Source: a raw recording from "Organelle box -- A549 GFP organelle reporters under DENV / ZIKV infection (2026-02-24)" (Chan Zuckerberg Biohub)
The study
Live A549 human lung adenocarcinoma cells, each well carrying one GFP-tagged organelle marker, are imaged in 3D every 6 hours on a spinning-disk confocal, uninfected (two replicate wells) or infected with Dengue or Zika virus. The collection allows organelles and cell shape to be compared across these conditions.

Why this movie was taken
It is one field of the uninfected control, well A2, among 17 control fields with this marker (wells A2 and B2); fields of one well may overlap and are not independent replicates. Nobody chose it for what it shows. Left panel: GFP-TOMM70, marking the mitochondrial outer membrane, as a maximum projection that may not span the whole cell depth, reduced in size, shown with gamma 0.7 and fixed contrast; the brightest parts can saturate. Right panel: label-free phase of the same field, one plane, reconstructed from brightfield. Scale 0.352 µm per pixel. Only 4 frames, at 0, 6, 12 and 18 h after the first; cells can move, divide or detach unseen between them. No correction for bleaching, drift or focus was added. Virtual-stain channels are not shown, and no channel reports infection.

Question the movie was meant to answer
What do the mitochondria, and the cells' shape, number and arrangement, look like over 18 h without virus, as a baseline for the infected wells?

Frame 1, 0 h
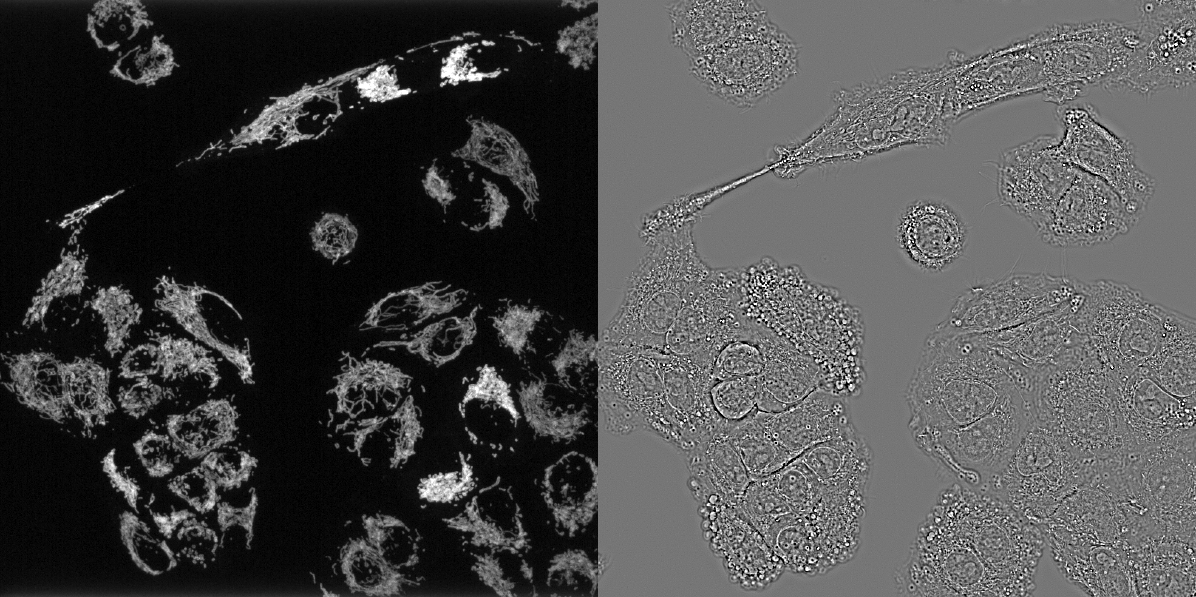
These are A549 lung carcinoma cells, epithelial cells that grow as cohesive islands and spread or crawl where there is free space. TOMM70 is an outer-membrane receptor that helps bring preproteins such as metabolite carriers to the TOM import pore, so its GFP tag outlines each mitochondrion. In mammalian cells generally, fusion, fission and transport along microtubules continually reshape this network. In other work TOMM70 also supports antiviral MAVS signalling (PMC7583919), but here, without virus, the movie asks how much mitochondria and cell arrangement vary on their own over 18 h.

At the start the cells are subconfluent, in islands separated by bare substrate. Most hold tubular networks gathered around dark nuclei. In the long spindle cell bridging the gap, tubules run along the cell axis, probably following aligned microtubules. Behind it in the bridge sit two cells with much brighter, denser perinuclear mitochondria, from higher tag expression or crowding in thicker cells; they still contain tubules, though the brightest parts saturate. One isolated cell is round, yet its mitochondria are threadlike, so it may be poorly spread or recently detached; mitosis is possible, but no chromosomes are visible to confirm it. In the left island two small domed cells press together, perhaps recently divided sisters. Some island-edge cells are packed with refractile granules, perhaps lipid droplets or vesicles, so uninfected cells are already heterogeneous.

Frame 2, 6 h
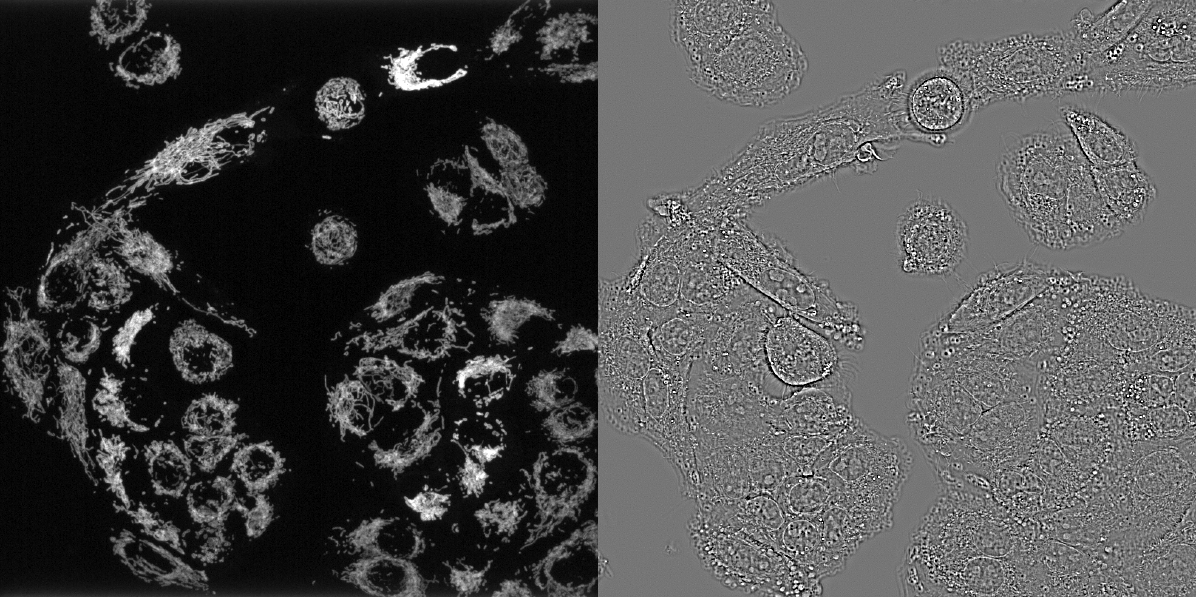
Over these 6 h the cells spread and rearrange without any field-wide mitochondrial collapse. The spindle-shaped cell moves roughly 25-30 µm along the bridge toward the left island. The thin, mitochondria-bearing process that joined the bridge to the island lay ahead of the cell, and the body has now filled it; its aligned tubules reach the island edge. This fits crawling along an established attachment, with mitochondria carried on aligned microtubules.

One cell in the bridge has rounded into a sphere and one in the island bulges up, both with sharp phase outlines. In the island cell, mitochondria ring a cleared centre; in the bridge cell, short rods and tubules fill the sphere. By elimination the bridge sphere is probably one of the two very bright cells seen at the start, since only one remains and the sphere lies close by; its projected signal is weaker now that its mitochondria are spread through a rounded body. Both may be preparing to divide, since mitotic cells generally round up, fragment their mitochondria through Drp1 and exclude them from the spindle. Without visible chromosomes, loss of adhesion remains possible.

The isolated cell is still compact after 6 h, making a normal mitosis unlikely and poor spreading the better explanation, although its footprint has widened slightly. The heavily granular upper edge of the island has given way to a smoother elongated cell with granules left at its tip, but whether the granular cell moved, cleared its granules or detached is unseen.

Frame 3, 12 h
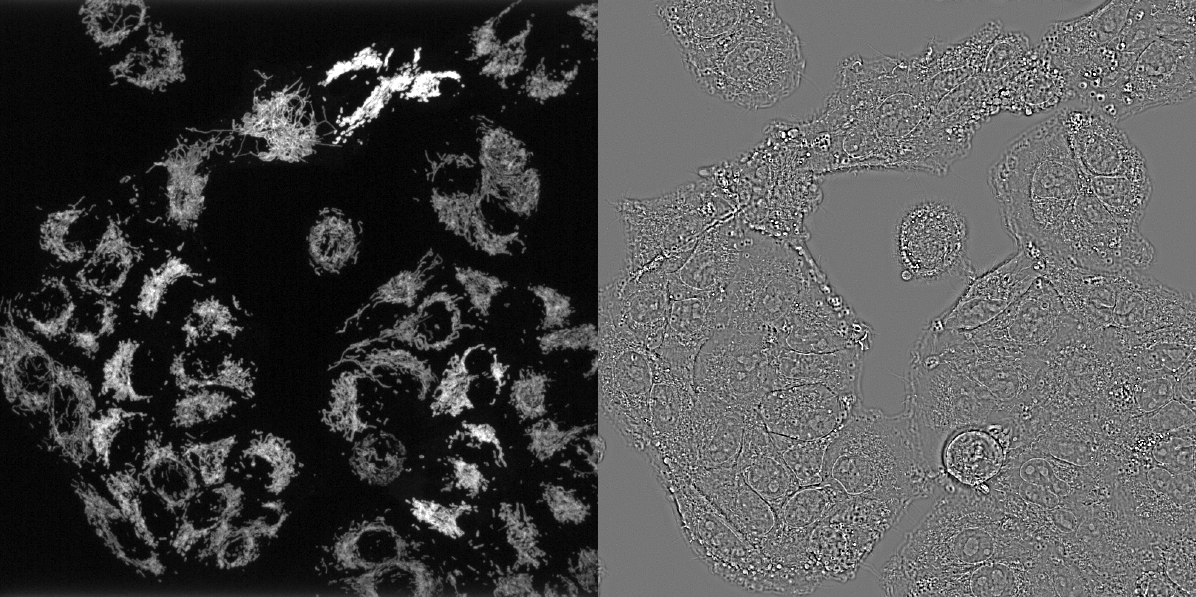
The islands are merging as cells spread and crawl into the gaps; cells now cover about three quarters of the field, against under 60% at the start. The bridge is a broad sheet with a smooth, concave lower edge, probably held under actomyosin tension between adhesions. The small upper cluster has joined the lower right island, which also now touches the left one.

Both cells that stood up at 6 h have flattened. Two groups of short, irregular mitochondria lie at the island cell's site, each with about as much signal as that cell had, so respreading is clear and division possible, although daughters cannot be traced. The bridge cell's fate is less clear. Another cell has rounded at the lower right island's edge, with dim, dispersed mitochondria where a flat cell with a crescent of tubules lay at 6 h; it may be entering mitosis.

In the bridge, one flat cell with a clear nucleus sends long tubules in several directions, unlike the earlier parallel arrays. If it is the former spindle cell, it has turned back along the bridge and its microtubules probably lost their single axis as it spread. The very bright mitochondria now form three elongated masses. Two very bright cells were there at the start, so the 6 h sphere may simply have respread among them; division and stretching are alternatives. The isolated cell stays compact with threadlike mitochondria but keeps spreading slowly, favouring poor spreading over rapid death.

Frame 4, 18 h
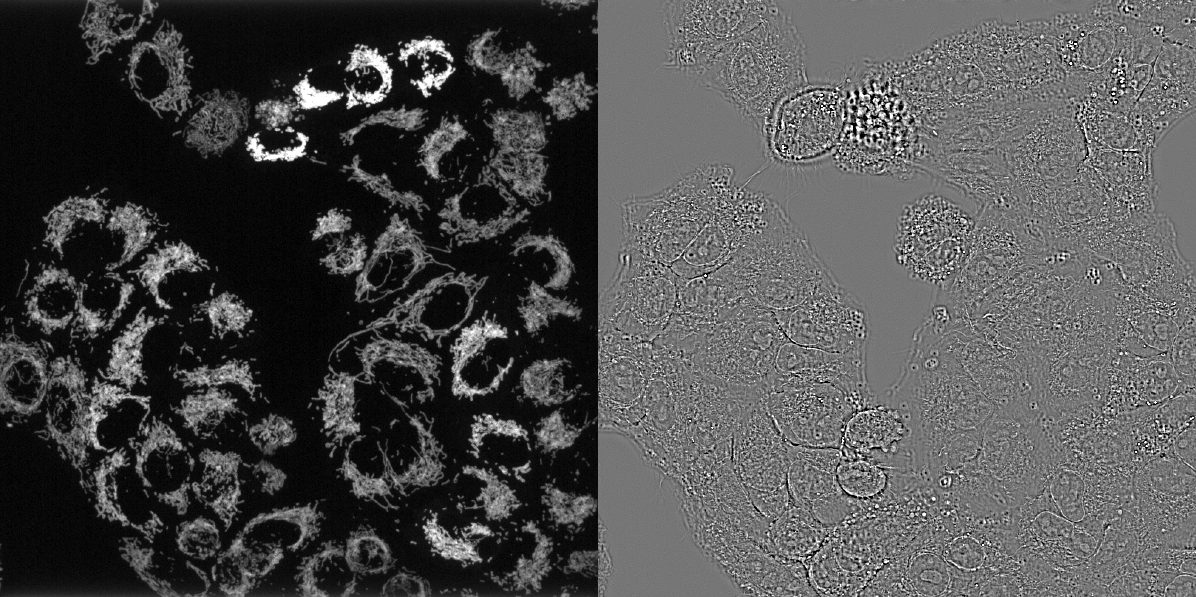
The bridge breaks from the left island while the gap between the upper and lower right islands fills with spread cells. The sheet that joined them has withdrawn, leaving about 15 µm of bare substrate crossed by one thin strand, probably a retraction fibre or residual adhesion; elsewhere the left island's upper edge has held or advanced. This fits actomyosin pulling harder than the remaining adhesions could hold, though cell rounding could have started the break.

At the broken end, a rounded cell with a dim, threadlike network and a fan of fine retraction fibres now touches the small cluster above it. It could be either cell that occupied this part of the bridge at 12 h, rounded by detachment or mitotic entry; other cells here also dim as they round, so its faint signal need not mean lost TOMM70. Its coarsely granular neighbour, beside a compact mitochondrial clump and a very bright crescent, looks stressed, but death is unproven. Four very bright masses now lie separately, some curving around nuclei; division and migration could both contribute.

Where a cell was round at 12 h, flat tubular networks now surround two neighbouring nuclear spaces, favouring respreading after division. Two compact cells near the junction of the islands are possibly daughters too. The formerly isolated cell touches the right island; its footprint has widened and holds two mitochondrial clumps with a boundary line between them, so it is probably now two compact cells. Most networks remain tubular, so this rearrangement occurs without virus or widespread mitochondrial fragmentation.

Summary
A549 cells combine cell-cell cohesion, crawling and division, while microtubule transport, fusion and fission are known to shape their mitochondria. GFP-TOMM70 shows mostly tubular networks around nuclei throughout.

At 0 h, islands are separated by bare substrate, and a stretched cell bridges one gap with its mitochondria aligned along its axis. By 6 h this cell has probably crawled 25-30 µm toward the left island, another bridge cell (probably one of two very bright ones) has rounded, and an island cell bulges up. By 12 h both have flattened, the bridge has broadened and the islands touch. One bridge cell sends tubules in several directions, probably because its microtubules lost a single axis. By 18 h the bridge has broken, leaving a thin strand over a gap of about 15 µm, while spread cells fill the space between the upper and lower right islands. The cell round at 12 h is replaced by flat networks around two nuclear spaces, so it probably divided. No mitosis was seen from start to finish, and cells can enter from outside the field.

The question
Partly answered. Without virus, most mitochondria remain tubular at all four times, ranging from parallel arrays in elongated cells (0 and 6 h) to radiating tubules (12 h) and perinuclear rings or crescents (especially 18 h); the share of network in short pieces stays near 5-6%. Cells spread from roughly 60% to 80% of the field, islands merge, and individual cells round up at 6, 12 and 18 h. One other control field from each well, A2 and B2, likewise fills in, keeps mostly tubular mitochondria and contains rounded and granular cells. Brightness, granularity and spreading vary widely from the start. Thus rounding, granules, dim round cells or a few compact networks alone would not indicate infection. In one field from the Zika well, by contrast, several flat cells carry short, swollen, ring-like mitochondria at 12 and 18 h, though no channel shows which cells are infected. One field, four frames and untracked cells cannot give division, death or fission rates, and the brightest networks partly saturate.

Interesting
1. Two very bright cells in the bridge at 0 h give way to three bright masses at 12 h and four at 18 h. Daughters may inherit a high-expression state, so brightness could mark a lineage; in a field from the Dengue well, a bright pair likewise becomes several adjacent bright cells within 12 h. Moderately likely; frequent imaging with a nuclear marker, plus TOMM70 measurement in sorted bright and dim cells, would test it.

2. The isolated cell widens only slowly, from about 480 to 650 µm² in 12 h, then at 18 h covers about 860 µm² with two mitochondrial clumps separated by a boundary. It probably divided without spreading, though another cell may have joined it. In another field of the same well, a compact granular cell likewise becomes two side by side by 6 h, and one has flattened by 12 h, so a compact, granular state need not be a dying one. Moderate confidence; track chromosomes and membrane, and stain focal adhesions.

3. At the broken bridge, a coarsely granular cell with a compact mitochondrial clump lies against a rounded cell at 18 h. Apoptotic blebbing, vacuolation or detachment could explain it, and its failure may have released the bridge, or followed its rupture. Low confidence; image every few minutes with annexin V, a caspase reporter and a membrane-potential dye, and cut similar bridges by laser to test the order.

